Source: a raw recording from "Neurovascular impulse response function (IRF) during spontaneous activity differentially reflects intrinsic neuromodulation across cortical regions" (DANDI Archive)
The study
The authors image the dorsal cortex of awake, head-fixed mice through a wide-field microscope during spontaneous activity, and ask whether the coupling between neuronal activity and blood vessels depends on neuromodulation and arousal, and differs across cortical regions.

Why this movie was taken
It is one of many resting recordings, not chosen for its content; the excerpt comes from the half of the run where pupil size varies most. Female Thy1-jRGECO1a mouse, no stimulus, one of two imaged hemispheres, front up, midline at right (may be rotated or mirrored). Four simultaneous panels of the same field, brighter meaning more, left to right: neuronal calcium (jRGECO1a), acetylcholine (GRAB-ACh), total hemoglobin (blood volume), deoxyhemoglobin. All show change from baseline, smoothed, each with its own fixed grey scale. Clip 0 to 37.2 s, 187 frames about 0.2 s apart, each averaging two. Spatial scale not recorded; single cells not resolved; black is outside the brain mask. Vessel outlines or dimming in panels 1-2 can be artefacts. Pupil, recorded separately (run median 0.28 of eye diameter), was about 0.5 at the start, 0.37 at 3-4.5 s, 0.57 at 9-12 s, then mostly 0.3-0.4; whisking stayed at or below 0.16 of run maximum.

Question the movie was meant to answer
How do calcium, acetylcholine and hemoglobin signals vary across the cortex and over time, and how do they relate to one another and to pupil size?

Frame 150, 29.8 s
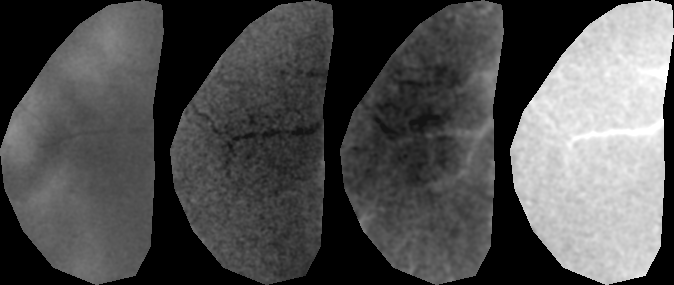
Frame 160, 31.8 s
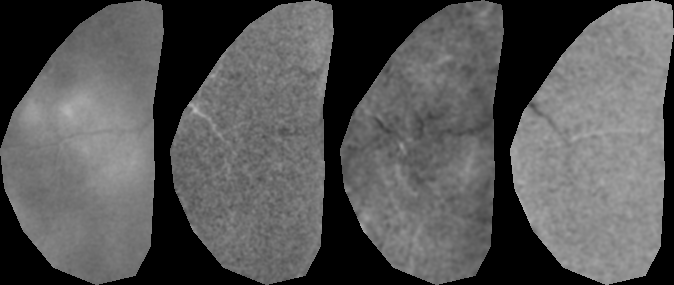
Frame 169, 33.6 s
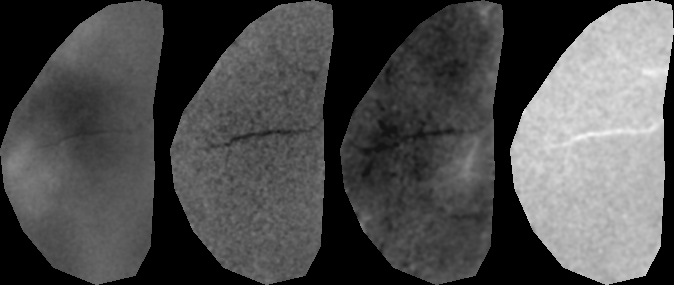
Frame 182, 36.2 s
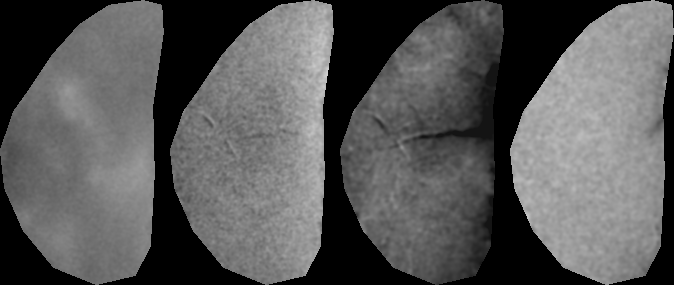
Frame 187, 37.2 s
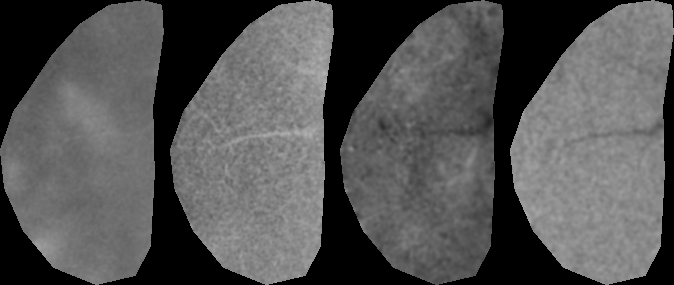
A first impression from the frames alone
Pyramidal silence falls on a fixed set of separate islands, resembling local off-periods in an awake cortex. Seen: at 30.8 s lateral and frontal-central patches are silent with more active tissue between and behind them. At 34.0 s patches at about the same two places are silent, with a third in posterior cortex. A frontal-central and a posterior silent patch also occurred together at 10.6 s, at similar positions. The islands are silent in different combinations. Inference: silence may be organised by modules that drop out independently, probably sensorimotor and visual, and not only by a shared drive. In other work local off-periods occur in awake animals, which is one candidate; surround inhibition from neighbouring active tissue is another. The notes followed mainly the frontal-central member.

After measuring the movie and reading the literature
Cortical quiet patches mostly overlap burst sites
In resting awake mice, patches of low neuronal calcium recur in certain cortical areas, but these are mostly areas that also light up in bursts, one of them slides along a strip rather than staying put, and nothing here shows that the neurons go silent.

What cannot be tested comes first: no spikes were recorded, so silence is unproven, and there is no atlas, so area names are inference.

The patches are real as a picture. At 30.8 s a lateral and a frontal-central (FC) patch are darker than the tissue between and behind them; at 34.0 s both places are dark with a third, posterior patch; at 10.6-11.0 s FC and posterior coincide. Most last 0.2-1 s. Their co-occurrence lies within chance for independent sites, in only 135 frames. Local blood volume follows local calcium, vessels do not match the trough map and fitted shift barely relates to the signals; but FC signal does correlate 0.42 with vessel-template strength.

'Fixed' fails for FC: its 70 trough positions slide along a strip, 20 px along and 4 px across. 'Silent' is not supported: troughs have no common floor. None of 6 traces passes the bimodality coefficient, though lateral absolute signal weakly prefers two Gaussians by BIC.

The requested trough-versus-burst comparison is the main result. Rechecking showed that my first maps included false extrema at the border; corrected maps still overlap in 6 of 6 movies from 4 mice (r 0.78-0.90), and across halves of a movie troughs match bursts about as well as other troughs. In a second run of this mouse trough maps agree at 0.76 and match bursts at 0.66-0.75. So dark places are mostly places that fluctuate strongly in both directions.

This is incomplete. Overlap is below covariance-matched surrogates in 5 of 6 movies, and troughs are more concentrated than surrogates in 6 of 6. With local background removal troughs occupy fewer places than bursts in 6 of 6, and overlap in this movie falls to 0.47; with hemisphere-mean removal only 1 of 6 intervals excludes zero. Lateral troughs do not mirror lateral bursts (-0.06). FC troughs were commoner when whisking was low (r=-0.67, 18 bins, uncorrected). Skewed bursts may explain the asymmetry; off-states or inhibition remain possible and untested.

Processing could contribute: pairs of frames were averaged, images smoothed (1 px in the movie, 4 px by me), the lowest values clipped, and only 37-42 s excerpts with variable pupil were seen. Patches visible in unsubtracted frames were not made by subtraction.

Nearest opened paper: PMC10592480, regional resting fluctuations in the same type of mouse. What is left is the trough-burst asymmetry. The source paper was not found; its abstract does not mention this. Verdict: real patches, mostly ordinary regional fluctuation, over-named as silence.

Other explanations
1. Local off-periods in wakefulness (about 0.08). For: local, combinations consistent with independence, more troughs when whisking is low, troughs more concentrated than surrogates. Against: no common floor, no site passing a two-state test apart from a weak BIC preference at lateral, sliding trough, overlap with burst sites; rat waking off-states are described as 50-100 ms, with 300-800 ms also mentioned (PMC5593855), though calcium decay blurs duration. Not excluded: needs spikes.
2. Surround inhibition (about 0.3 as a contributor within the modal account, not exclusive). For: FC anticorrelated with the site between/behind (-0.65), bright lateral neighbour in the FC trough average. Against: mean subtraction forces some anticorrelation. No inhibitory cells imaged.
3. Vessel, motion or haemoglobin-correction artefact as main cause (about 0.07). For: FC r=0.42 with vessel-template strength, no motion correction. Against: no vessel overlap, weak relation to fitted shift, patches much wider than it.
4. Display, averaging or mean-subtraction artefact (about 0.03). Patches are visible in unsubtracted frames.
Remainder (about 0.1): another nonlinear process that concentrates troughs.

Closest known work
NEAREST, opened at passages: PMC10592480, Thy1-jRGECO1a wide-field imaging of awake resting mice. Same: regionally distinct resting fluctuations, fine parcellation from resting data, strongest in anterior lateral frontal, lateral somatosensory and visual cortex. Left as new: trough-versus-burst maps and the greater concentration of troughs, not seen in the passages read.
PMC10015011 (opened at passages): more local source/sink/saddle waves in awake cortex. Same: local moving patterns. Differs: voltage, no trough maps.
PMC7026117 (opened at passages): spontaneous limb and barrel motifs. Differs: depolarising peaks.
PMC9876570 (opened at passages): cortical voltage deactivation around awake ripples. Differs: widespread, strongest in retrosplenial cortex.
PMC12632314 (opened at passages): optogenetically induced local OFF periods in awake mice. Differs: induced, spikes recorded.
PMC5593855 (opened at passages): summarises Vyazovskiy 2011 local off-states in awake rats. Differs: multi-unit silence.

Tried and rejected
- Fixed-point islands: rejected for FC only; its positions spread along a strip. Lateral and posterior were not tracked.
- Two-state silence: not supported at FC or posterior; lateral absolute weakly prefers two Gaussians.
- Vessel overlap, repeated frames, clipping, rigid shift as main causes.
- Marginal-matched surrogates: rejected for peaks as well as troughs, and they disturb the spatial covariance, so uninformative; done with border extrema.
- My earlier statement that trough-peak overlap is 'close to surrogates' is withdrawn: it is lower in 5 of 6 with true extrema. Border extrema also hid the asymmetry in this movie (a check vs 38).
- One script failed and was rerun; one search was refused.
- Not possible: spikes, atlas registration, whole-run clustering (only 37 s excerpts).

